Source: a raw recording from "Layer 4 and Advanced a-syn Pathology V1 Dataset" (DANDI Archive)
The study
Alpha-synuclein preformed fibrils, which seed Lewy-like aggregates, were injected into mouse primary visual cortex (V1). Neuronal calcium was then imaged in vivo, in layer 4 at 3-6 months after injection and, in other mice, at a more advanced stage of pathology.

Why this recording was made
It is one of many runs, not chosen for what it shows. It is a spontaneous activity run in live Scnn1a-Cre:GCaMP8s mouse 1302, 5 months after injection; the file does not say whether this mouse received fibrils or was a control. Two-photon imaging of GCaMP8s, mainly in layer 4 excitatory neurons; it brightens when they fire and does not label aggregates. Left: fluorescence, fixed contrast. Right: same field, dF/F above each pixel's 30th percentile in this clip, black 0% to white +109%; fine speckle is noise, embossed edges are tissue motion. The clip is 0-59.6 s, 150 frames, from raw frames 2371-2970 of 3000 (10 per s), 4 averaged per frame, so brief events are blurred. Frames were rigidly aligned and smoothed; bleaching is uncorrected. Spatial scale is not recorded; the view may be rotated or mirrored.

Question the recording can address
Which cells change in brightness during this minute without a stated stimulus, when, and how are they distributed across the field?

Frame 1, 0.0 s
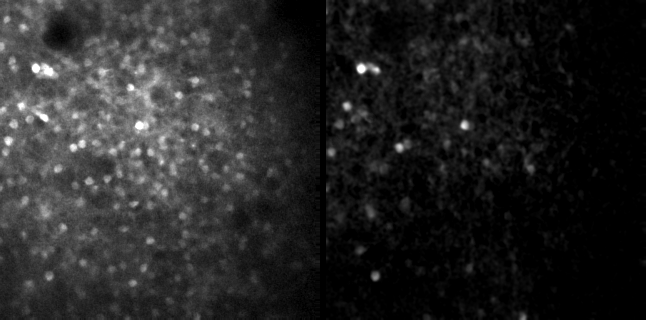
These are mostly excitatory layer 4 neurons of the mouse primary visual cortex, packed as small round somata in a haze of their own and out-of-focus processes. In other work, such cells take thalamic visual input, excite one another and drive layer 2/3, while local inhibitory neurons keep their firing sparse. Each spike opens voltage-gated calcium channels, and GCaMP8s brightens as it binds the calcium that enters, then dims as pumps and buffers clear it. With no stated stimulus, firing here would reflect ongoing thalamic and cortical drive and the animal's arousal. Fibril-seeded alpha-synuclein could disturb synapses or excitability, but this mouse's treatment is unknown and aggregates are unlabelled, so the clip shows activity only.

At this moment the network is sparsely active. Many somata carry visible indicator, yet only a handful stand well above their own baseline in dF/F, the strongest being a cell beside a dimmer active neighbour, near a round dark gap that is probably a blood vessel. Other active cells are scattered among quiet ones, so no population-wide burst is under way. Several bright somata show little dF/F, so their brightness probably reflects expression or resting calcium. The dim flank cannot be judged silent, because little signal reaches the detector there.

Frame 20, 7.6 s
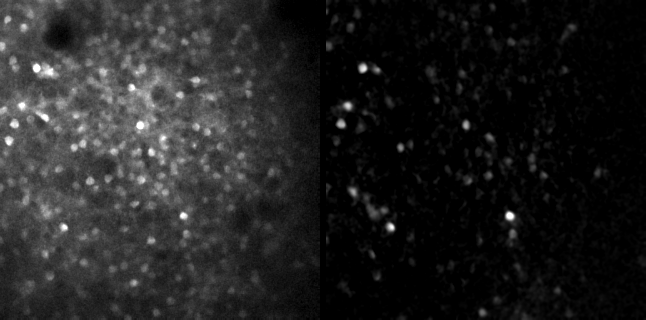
The active set is turning over cell by cell rather than as one population burst. The bright neuron near the centre peaks around 2.4 s, holds close to that level until about 5 s, then loses more than half of it by 6.4 s. A neuron in the lower-left part of the field, near baseline at the start, climbs by 2.4 s and stays high. Another below the centre stays dim until 6.4 s, then is among the strongest at 7.6 s, and an active cell low in the field at the start fades early.

GCaMP8s signals from brief firing usually decay within about a second, so the central and lower-left neurons probably kept spiking, as did the pair near the presumed vessel, which waxes and wanes without going quiet. Staggered timing suggests that each cell is following its own mix of inputs. Fainter haze between somata also rises from 3.6 to 5.6 s and again near 7 s, then falls by 7.6 s. Somata stay equally sharp throughout, which favours shared neuropil activity over a change of focus; in layer 2/3 of V1, neuropil calcium fluctuates coherently over at least 200 µm [PMC5519560]. A small axial shift cannot be excluded.

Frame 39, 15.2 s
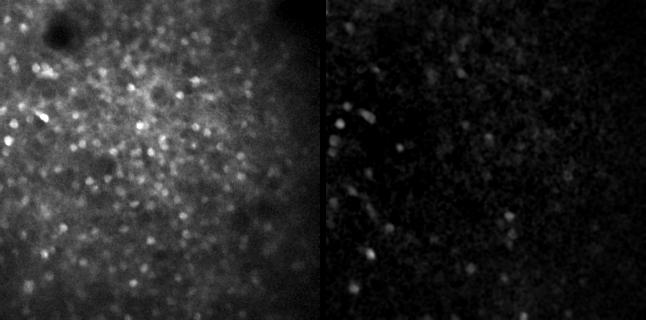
The network becomes quieter overall, with only a few neurons leading at a time. The neuron below the centre stays strong to about 9 s, then sinks close to baseline by 12.8 s, and the pair near the presumed vessel, which earlier never went quiet, has done so by 14.0 s. Brief, strong rises replace them: one neuron low on the left and one in the upper centre by 11.2 s, one left of centre at 12.8 s, one near the left edge at 14.0 s. Each loses about half its signal over the next one to two seconds, as expected for short bursts whose calcium is cleared once spiking slows.

At 8.8 s somata appear doubled and lose sharpness, so the brain moved, perhaps because the mouse did. In other work, running raises layer 4 excitatory activity, more under visual stimulation than in darkness [PMC5030095]; no lasting population rise follows here. The haze falls from 13.2 to 14.0 s while somata stay equally sharp and the pair falls silent, so shared neuropil activity probably declined with the firing, and focus is a weaker explanation.

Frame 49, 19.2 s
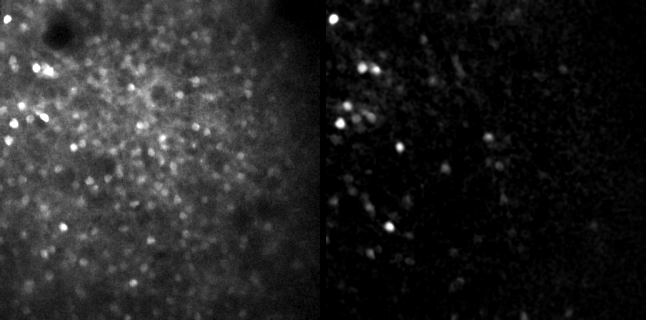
The network moves from its lull into a more coordinated episode, in which many neurons become active within about a second while most stay near baseline. The haze between somata rises first, at 15.6 s, and the pair near the presumed vessel begins at 16.0 s. By 16.4 s, neurons near the left edge, in the lower left and around the centre have joined, and the number of clearly active somata climbs from about 2 to about 14 by 17.6 s. This overlap suggests a shared drive, such as a thalamic or cortical volley amplified by recurrent excitation, or a shift in arousal, so independent inputs alone no longer fit well. Many of these cells, including the pair and the lower-left neuron, were also active together during the first eight seconds, so part of that ensemble is being re-engaged.

The cells then diverge. Central neurons flare in turn, at 17.2 and 18.0 s, and fade, whereas the pair, a neuron left of centre and the lower-left neuron stay high to 19.2 s, probably by continued spiking. Another near the upper-left corner joins by 18.4 s. The haze, strongest on the left during the onset, falls by 18.8 s while these somata stay bright. The left-sided clustering may partly reflect poor signal from the dim flank.

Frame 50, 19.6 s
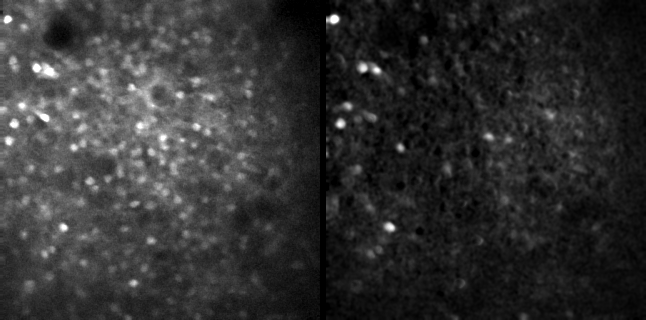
The episode begins to break up among its most active cells while the diffuse signal between somata climbs across nearly the whole field within 0.4 s, by about 13% and by more toward the dim flank. The neuron left of centre falls sharply, and several near the left edge dim, as expected when spiking slows and calcium is pumped out. The pair near the presumed vessel, the upper-left neuron and the lower-left neuron remain high, so their firing has probably continued.

The diffuse rise is probably a volley reaching many axons and dendrites at once, with too few spikes per soma to light up individual cells. Somata keep their places and most of their sharpness, and the spaces between them brighten proportionally more than the cell bodies do. Many dark pits fall on somata, as expected where quiet cells fail to brighten with the neuropil around them. A small axial shift may still contribute. A central neuron stays active, while a close neighbour and a spot farther toward the dim flank stand out modestly; the flank spot lies where the diffuse rise is strongest, so it may be neuropil rather than a recruited cell.

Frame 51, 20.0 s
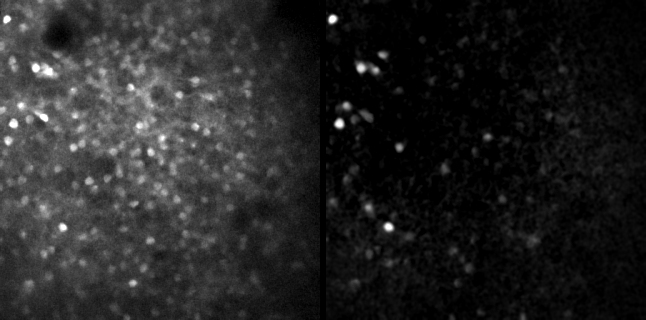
The diffuse signal collapses across most of the field within 0.4 s, lingering slightly toward the dim flank, while strongly active neurons stay bright. The broad rise at 19.6 s was therefore brief, and since somata neither shift nor change sharpness as it ends, a short shared neuropil volley remains the better reading. Such a fast fall leaves room for a small axial shift as well. No comparable wave of firing appears in the somata, so any such input recruited few cells in this plane.

The active cells remain concentrated on the left. The upper-left neuron, the pair near the presumed vessel and the lower-left neuron persist, probably through continued spiking. The left-edge neurons largely hold their level, one of them slightly brighter, so the episode is not simply ending. A neuron beside the pair and another just above the lower-left neuron now stand out, perhaps newly recruited. The central neuron weakens, and its close neighbour and the spot toward the dim flank nearly disappear along with the haze, so those two were probably not strongly recruited.

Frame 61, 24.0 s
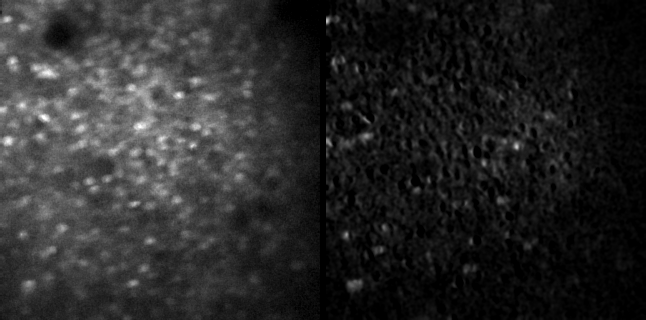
The active ensemble hands over to new neurons, so network activity continues while its membership changes. The lower-left neuron drops sharply by 20.8 s while a close neighbour rises, and a neuron beside the left-edge group also switches on; both newcomers stay high to 23.2 s, probably through repeated spiking. Meanwhile the pair near the presumed vessel fades over about three seconds, and the upper-left neuron follows after 22.4 s.

Two neurons below and right of the centre climb from 20.8 s and remain strong to 23.2 s, so activity is no longer mainly left-sided. Another between them and the left edge peaks briefly at 22.0 s. Staggered recruitment probably reflects changing inputs, with recurrent excitation and inhibition helping to redistribute firing. By 23.6 s the newcomers are all dimming, the two right of centre to about half to two thirds of their peak, so the ensemble is already winding down.

The haze on the left rises at 23.2 s while somata stay sharp, probably local neuropil activity. At 24.0 s the tissue moves, smearing somata and embossing dF/F, so the further drop in this frame cannot be read as silencing. The mouse may have moved, but any arousal response is hidden for now.

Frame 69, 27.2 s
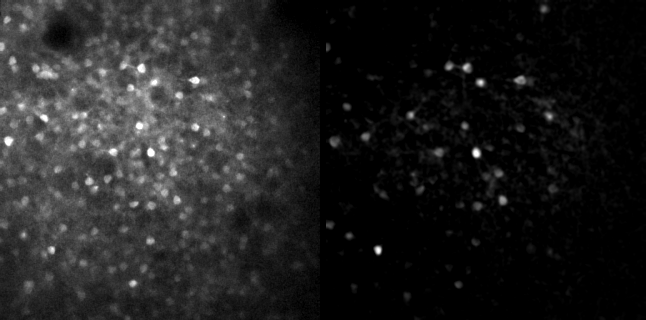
The network recruits a new sequence of neurons after the tissue settles, while the ensemble that led before 24.0 s stays down. The neurons below and right of the centre and the one beside the left-edge group do not recover when somata sharpen at 24.4 s, so their loss was mostly real, although motion exaggerated the step. A central neuron rises from 24.4 s, is strong by 24.8 s, then fades after 26.0 s. Its neighbour just below, not prominent at 25.2 s, climbs steeply by 26.0 s and stays bright, probably through sustained spiking. By 26.8 s a cluster in the upper centre and a neuron farther toward the dim flank join, the lower-left newcomer fires again after its decline, and several weaker cells are active by 27.2 s.

The haze falls late in this sequence, exposing thin processes beside the upper-central cells, probably dendrites. One upper-central neuron jumps from baseline within 0.4 s while its surroundings stay equally sharp, so refocusing cannot explain the recruitment. If the mouse moved at 24.0 s, arousal may have raised excitability; the response is nonetheless sparse and staggered, perhaps because recurrent excitation is checked by inhibition.

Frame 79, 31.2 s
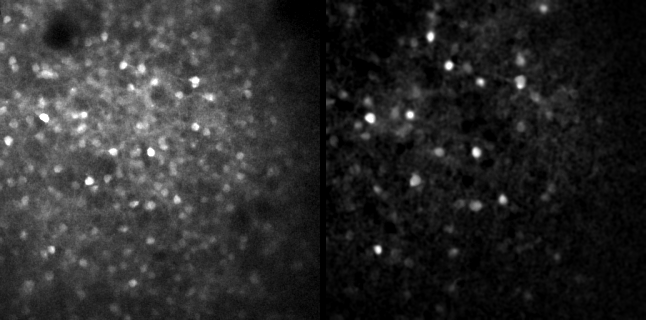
The network keeps a persistent core of active neurons while others join or drop out over seconds, so activity builds without becoming a population burst. The lower-left neuron and the central one stay well above baseline to 31.2 s. The central cell dips at 28.4 s and then recovers, which suggests repeated spiking, as calcium from a single burst should have cleared by now. A neuron below the centre flares by 28.4 s and weakens by 30.0 s.

Two adjacent upper-central neurons, both active at 27.2 s, diverge: one intensifies by 30.0 s while the other fades. A focus shift should affect such close neighbours alike, so their firing probably differs. Others climb gradually, including one nearer the upper edge and one toward the left edge, both strong by 31.2 s, when about 15 somata stand clearly above their surroundings.

Broad haze rises at 28.0 s, falls by 29.2 s and climbs again by 31.2 s as more somata become active, with no change in soma sharpness, so it probably reflects shared neuropil activity. Around a sustained neuron left of centre, a more local haze also grows, probably from neuropil or out-of-focus cells sharing its drive.

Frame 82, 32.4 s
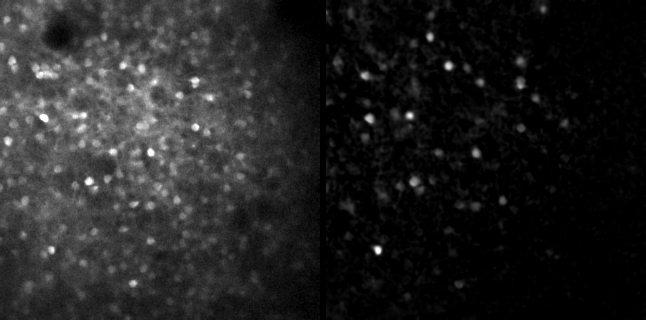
The network begins to quieten as several of its active neurons wind down together, with little new recruitment. The neuron below and right of the centre and the sustained central neuron dim by 32.0 s, while the surrounding haze is still near its peak, so lower spiking and calcium clearance explain that fall better than the haze does. An upper-central cell and others also weaken by 32.4 s. The haze drops by about a tenth across the field in the last 0.4 s while somata stay in place and sharp, so shared neuropil activity has probably ended too, though a small axial shift cannot be excluded.

The lower-left neuron holds its level through this drop and probably kept spiking. Against the trend, an elongated body directly beneath the pair near the presumed vessel brightens by 32.0 s and stays up as the haze falls. The pair itself remains at baseline, so this is probably a separate neuron that starts firing now. The local haze around the neuron left of centre fades too, consistent with neuropil or out-of-focus activity ending.

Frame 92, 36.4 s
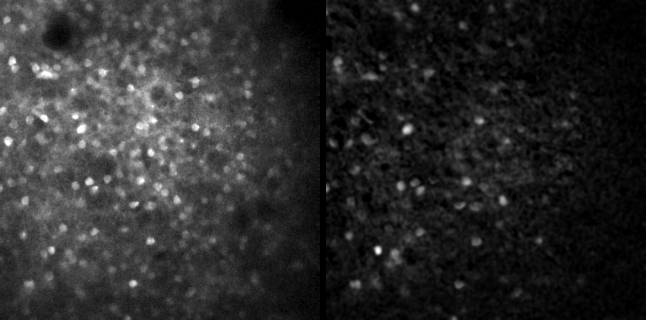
The network keeps a small active ensemble while its membership changes, most clearly in a handover between adjacent neurons left of centre. The upper one fades by 33.6 s as its neighbour just below rises steeply from 33.2 s, then stays strong to 36.4 s. Somata around them hold their positions, so tissue displacement cannot explain the swap; the two probably receive different inputs, although inhibition recruited by one could also help quiet the other.

The central neuron and several upper-central ones lose most of their signal by 34.4 s, extending the wind-down. The pair near the presumed vessel stays near baseline, but a neuron beside it flares to a peak at 34.0 s and weakens by 36.4 s, while the elongated body beneath it stays moderately active. Another neuron below the centre joins by 35.2 s and persists, as do weaker cells near the lower-left neuron, which itself stays high and probably keeps spiking.

Diffuse signal rises at 34.4 s, falls by 35.2 s and returns at 36.4 s. Somata remain sharp, so shared neuropil activity is the likelier source, although crescent edges on some cells at 36.4 s show that the tissue also shifted slightly.

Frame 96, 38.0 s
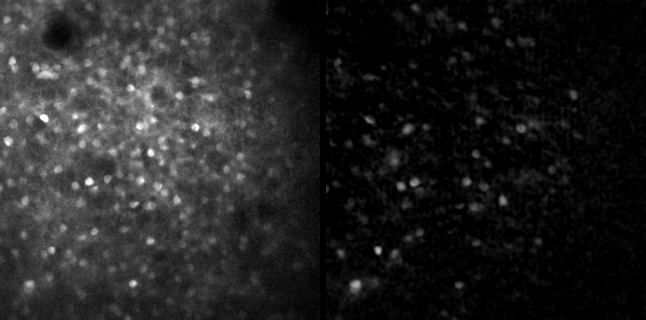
The network keeps a sparse ensemble active while its membership shifts again, and no population burst emerges. The diffuse signal climbs further at 36.8 s, then drains away by 38.0 s. Somata stay sharp throughout and the spaces between them brighten more than the cell bodies, so a shared neuropil wave is the likelier source, although slight tissue motion may add some of the dark edges.

The neuron left of centre that took over from its neighbour weakens by 37.2 s and stays lower, probably as spiking slows. Farther below, one of three closely grouped neurons brightens sharply at 37.2 s as the cell just beneath it fades, while the third stays active. The bright one had dipped only one frame earlier, so this may be renewed firing in a cell already active, with a small plane change contributing.

A neuron near the lower-left corner rises from 36.8 s and remains strong as the haze falls, so it was probably recruited by real firing; the faint halo around it may be neuropil or scattered light. The persistent lower-left neuron remains active nearby, and weaker cells toward the dim flank emerge by 38.0 s.

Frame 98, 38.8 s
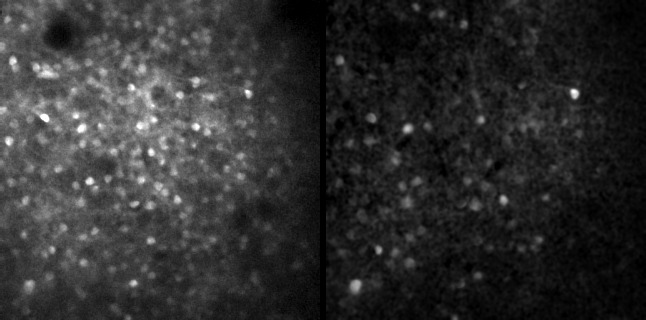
A neuron near the dim flank fires strongly while several others fall, so the ensemble changes membership again without a population burst. The flank neuron is only modestly active through 38.4 s, then becomes the brightest cell in dF/F by 38.8 s, a rise within 0.4 s that probably reflects a short spike burst. A thin process, probably a dendrite, appears beside it, leading back toward the centre; spikes spreading into that dendrite could have raised its calcium.

The diffuse signal rises by about a tenth across the field in the same step. Somata keep their positions and sharpness, so this is probably a shared neuropil volley arriving with the burst, not a change of plane. The flank neuron rises far more than its surroundings, so haze alone cannot account for it. A neuron right of centre, the pair of active cells below and left of centre, and the persistent lower-left neuron stand out less, probably through less spiking seen against the brighter neuropil. The neuron left of centre strengthens again, and the one near the lower-left corner stays high and probably keeps firing.

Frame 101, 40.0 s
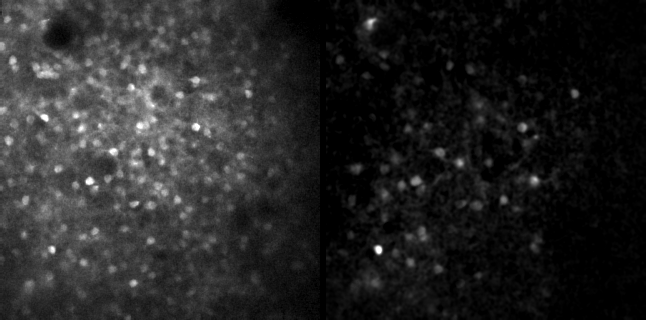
The ensemble turns over again, with some neurons finishing bursts as others begin. The neuron near the dim flank stays bright at 39.2 s, then fades by 40.0 s, as expected when calcium is cleared after a short burst. The neuron near the lower-left corner, which had seemed to be firing steadily, dims by 39.6 s and is almost gone by 40.0 s. The persistent lower-left neuron does the opposite, climbing sharply at 39.6 s and staying bright, probably through a renewed burst, so its earlier dimming was not the end of its activity.

A neuron right of centre rises by 39.2 s and holds. One near the centre and another below and right of it brighten between 39.6 and 40.0 s, just as the haze collapses, so haze cannot explain their rise, although refocusing may sharpen it. Faint thin processes emerge near these cells, probably dendrites or axons. A crescent on the rim of the presumed vessel could be tissue displacement or a cell beside it.

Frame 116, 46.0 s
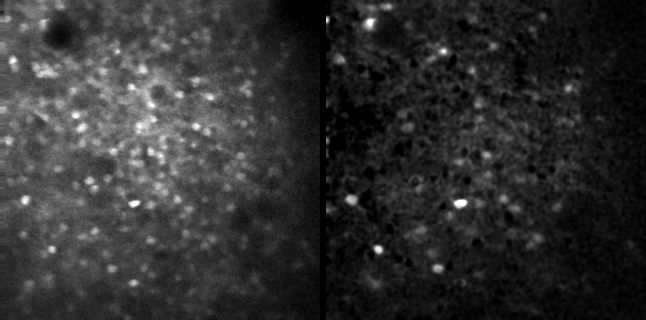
The network falls to a quieter level by 40.8 s, with the diffuse signal at its lowest so far near 41.2 s, then a few neurons fire strongly at staggered times. A neuron below the vessel-like gap near the upper-left corner is active from 40.4 s, climbs from 42.0 s and peaks around 42.4 to 43.2 s. One left of centre follows, peaking around 43.2 to 43.6 s, and both fade by 44.8 s. A lag of roughly half a second or more argues against one common brief volley, though overlapping slower input remains possible. The persistent lower-left neuron declines to a low level by 43.2 s, then is bright again by 44.0 s, so it fires in repeated bouts rather than continuously.

By 46.0 s a neuron below the centre has flared from near baseline, and others near the left edge and low in the field are strong. Haze returns from 45.6 s as somata soften slightly, so motion probably contributes to the broad rise, alongside neuropil activity. It cannot explain that flare, which far exceeds its surroundings. The bright rim signal beside the gap persists through low-haze moments, favouring a cell there over brief displacement.

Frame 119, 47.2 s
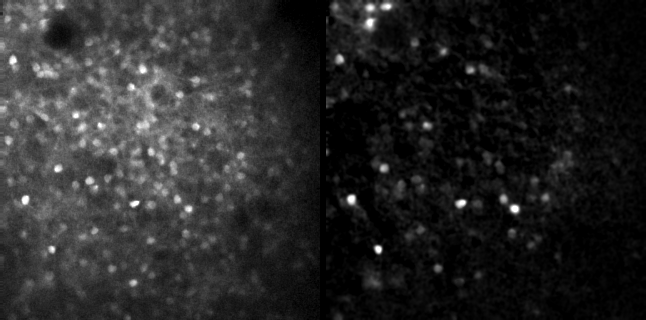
The network recruits more neurons as a broad neuropil signal surges, and most cells nevertheless stay near baseline. The diffuse signal reaches its highest level so far at 46.8 s, about 15% above the field's usual level, while somata are back in place and close to their usual sharpness, so shared input probably contributes more than motion. A neuron below and right of the centre, faint through 46.4 s, becomes strong by 46.8 s and brighter still at 47.2 s as the haze drains away, so haze cannot explain its rise. Its close neighbour is only moderately active, so the two probably receive partly different drive.

A neuron between the centre and the left edge jumps by 46.8 s and is already weaker at 47.2 s, as expected of a short burst. Left of centre, one neuron fades after 46.4 s and another nearby emerges at 47.2 s. The neuron that flared below the centre remains strong with slight dimming, and the lower-left neuron stays bright; both probably kept spiking.

Two cells at the upper border, beside the active cell near the vessel-like gap, also brighten through 46.8 to 47.2 s. Shared input could link them, though motion at the image edge may contribute.

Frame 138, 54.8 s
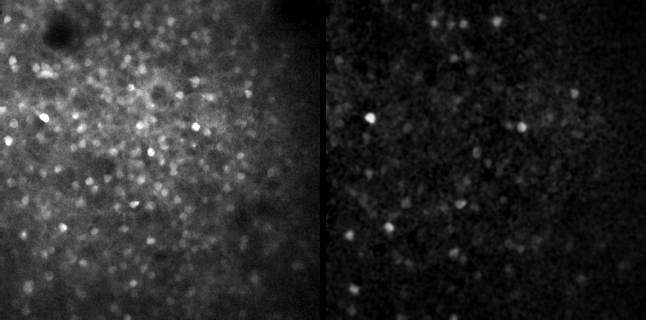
The network first reaches a high point, then sinks into one of its quietest phases before a few neurons begin to reactivate it. At 47.6 to 48.0 s as many somata are active as at any earlier moment, and a lower-left neuron nearer the edge flares to join them. The strong neurons below the centre, below and right of it, near the left edge and beside the vessel-like gap then dim from 48.4 s and lose most of their signal by 50.8 s. A single burst should clear faster than this, so their spiking probably tapered off, perhaps as shared drive weakened. The formerly persistent lower-left neuron is dark by 50.4 s and stays low, while the neuron that flared at 48.0 s fires again around 50 s and then holds a modest level.

Recovery is sparse. A neuron near the dim flank flares at 52.4 s and fades within about a second. Toward the left edge, one cell weakens as its neighbour just above climbs to become the strongest by 54.8 s. A neuron right of centre, another in the lower left and a loose row near the upper edge also rise. Somata stay sharp as a modest haze returns, so these are probably real, locally differing bursts.

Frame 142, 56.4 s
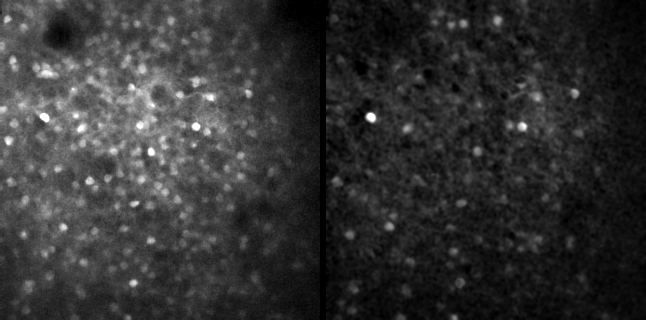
The network continues its sparse reactivation, as activity shifts from the lower left toward the centre and the side nearer the dim flank. The strongest neuron, toward the left edge, stays bright throughout and probably keeps spiking. The cell right of centre does the same and intensifies by 56.0 s. A central neuron rises by 55.6 s, well above its surroundings, but dims by 56.4 s as haze climbs further, a short bout that background cannot explain. A neuron left of centre also emerges at 55.6 s and holds. Meanwhile lower-left cells and one below the centre weaken by 56.4 s, probably as spiking slows.

Above the right-of-centre cell, another neuron brightens steadily from 55.6 s, and a thin process, perhaps a dendrite, appears beside it by 56.4 s. Broad haze builds over the same period to about 13% above the field's usual level while somata stay sharp, so shared neuropil activity is the likelier source. A slight tissue shift at 56.4 s may add some of the dark pits.

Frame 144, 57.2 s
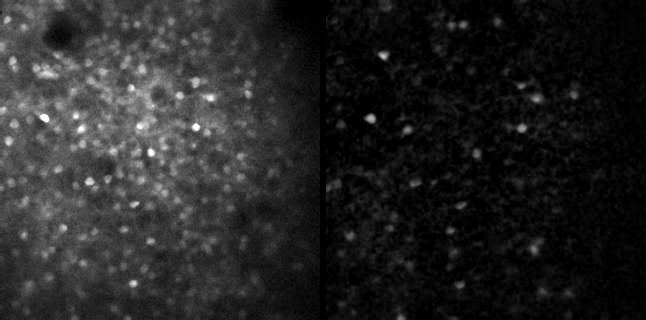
The ensemble keeps turning over as the diffuse signal drains away, falling by about a tenth by 57.2 s with no clear change in soma sharpness, which is compatible with a neuropil wave ending. A neuron just below the vessel-like gap, with no clear signal at 56.8 s, stands out by 57.2 s, and one in the lower part of the field toward the dim flank is also visible. The first rises steeply against the falling haze, so it was probably recruited by new spiking.

The strongest neuron toward the left edge and the cell right of centre weaken but stay active, through slower spiking, lost background or both. Above the latter, the steadily active neuron persists with some dimming, while a small neighbour flares at 56.8 s and is already weaker at 57.2 s, perhaps a short burst. The thin process noted there at 56.4 s fades as the haze drains and the neuron dims, so it may be either a dendrite losing calcium or an edge made by slight tissue movement.

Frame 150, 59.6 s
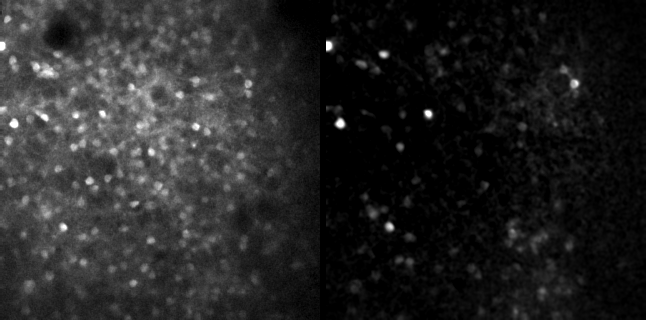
The network ends the clip with a new small ensemble firing strongly while most neurons stay near baseline. A neuron left of centre flares by 58.0 s as the haze drains and stays bright to 59.6 s, probably through repeated spiking. A left-edge neuron climbs over the same period as the formerly strongest cell near it fades. A lower-left neuron strengthens by 58.8 s, and another at the left border joins then. The right-of-centre cell declines gradually, as expected when spiking slows and calcium is cleared. The left-side recruits rise against a very dark background, so haze cannot explain them.

At 59.6 s a neuron near the dim flank flares within 0.4 s, with a faint arc beside it that could be dendrite or a motion edge. Haze returns mainly toward that flank, first in its lower part, then around this cell. This could be local neuropil activity, but a tilt in the imaging plane is also possible. Activity thus remains sparse and shifting, without a population burst.

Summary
Layer 4 excitatory neurons of V1 combine thalamic input with excitation from one another, while local inhibition limits their firing. GCaMP8s reports the calcium that enters with spikes. Over this minute the network stayed sparsely active, with changing membership; even at its peaks only about a fifth of the cells that were ever active were up together. A few cells led at first. After a lull near 14 s, many neurons, mostly on the left, rose within about a second around 16.4 s, suggesting shared drive. From 20.8 s activity passed to other cells, which wound down around a tissue movement at 24.0 s. Sequential recruitment then built up to 31.2 s and faded by 34.4 s. Staggered bouts followed, with the strongest recruitment at 46.0-48.0 s, near-quiet around 51-54 s, and a new small ensemble by 59.6 s. Some neurons stayed bright for many seconds, probably through repeated spiking; others faded within a second or two. Broad haze rose and fell by 10-15%, mostly with somata still sharp and tending to accompany or slightly precede somatic firing, so it was probably largely shared neuropil activity, with true motion clear at 8.8 and 24.0 s and milder near 46 s.

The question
Partly. Scattered somata across the field brightened at different times, often beside quiet neighbours. At 0.0 s the pair near the presumed vessel and a central cell led. At 20.0 s activity was concentrated on the left, and at 36.4 s it was more scattered, with a left bias. At 46.0 s a cell below the centre dominated, while at 59.6 s cells on the left and one near the dim flank were strong. Timing is good only to about 0.4 s, and spikes cannot be counted. Movement at 8.8 and 24.0 s obscures weak changes, small axial shifts cannot be excluded elsewhere, the dim flank hides activity, and a cell that stays active raises its own baseline. The clip cannot show an alpha-synuclein effect.

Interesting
1. Part of an ensemble recurs. The cells active at 4-7 s are largely those active at 17-20 s (pattern correlation 0.79), more than expected from time-shifted traces. Some, including a left-edge and a lower-left cell, return at 59.6 s with a neuron beside the pair (0.44 against 20 s), whereas a different lower-left cell dominates at 36.4 and 46.0 s. This could reflect recurrent wiring or shared input. Confidence is moderate for the first recurrence and lower for the second, because the times were chosen after viewing and slow axial drift could contribute. Volumetric imaging and the same comparison over the full run would test it.

2. Neighbouring neurons swap activity, most clearly left of centre around 33.2 s. They may receive different inputs, or one may suppress the other through interneurons. I am fairly confident in the swap, not its cause. Single-cell optogenetic stimulation with paired recording could separate these.

3. Some somata, including an elongated one toward the left edge, are bright yet show little dF/F at 0.0 s. The elongated cell later brightens strongly near 31 and 56 s and falls below its own baseline near 47 s, so high expression alone cannot explain it; a varying, often raised firing rate is possible, as are raised resting calcium and small plane changes. Confidence is low. A calcium-independent co-label, calcium-lifetime imaging and targeted recording would distinguish them.

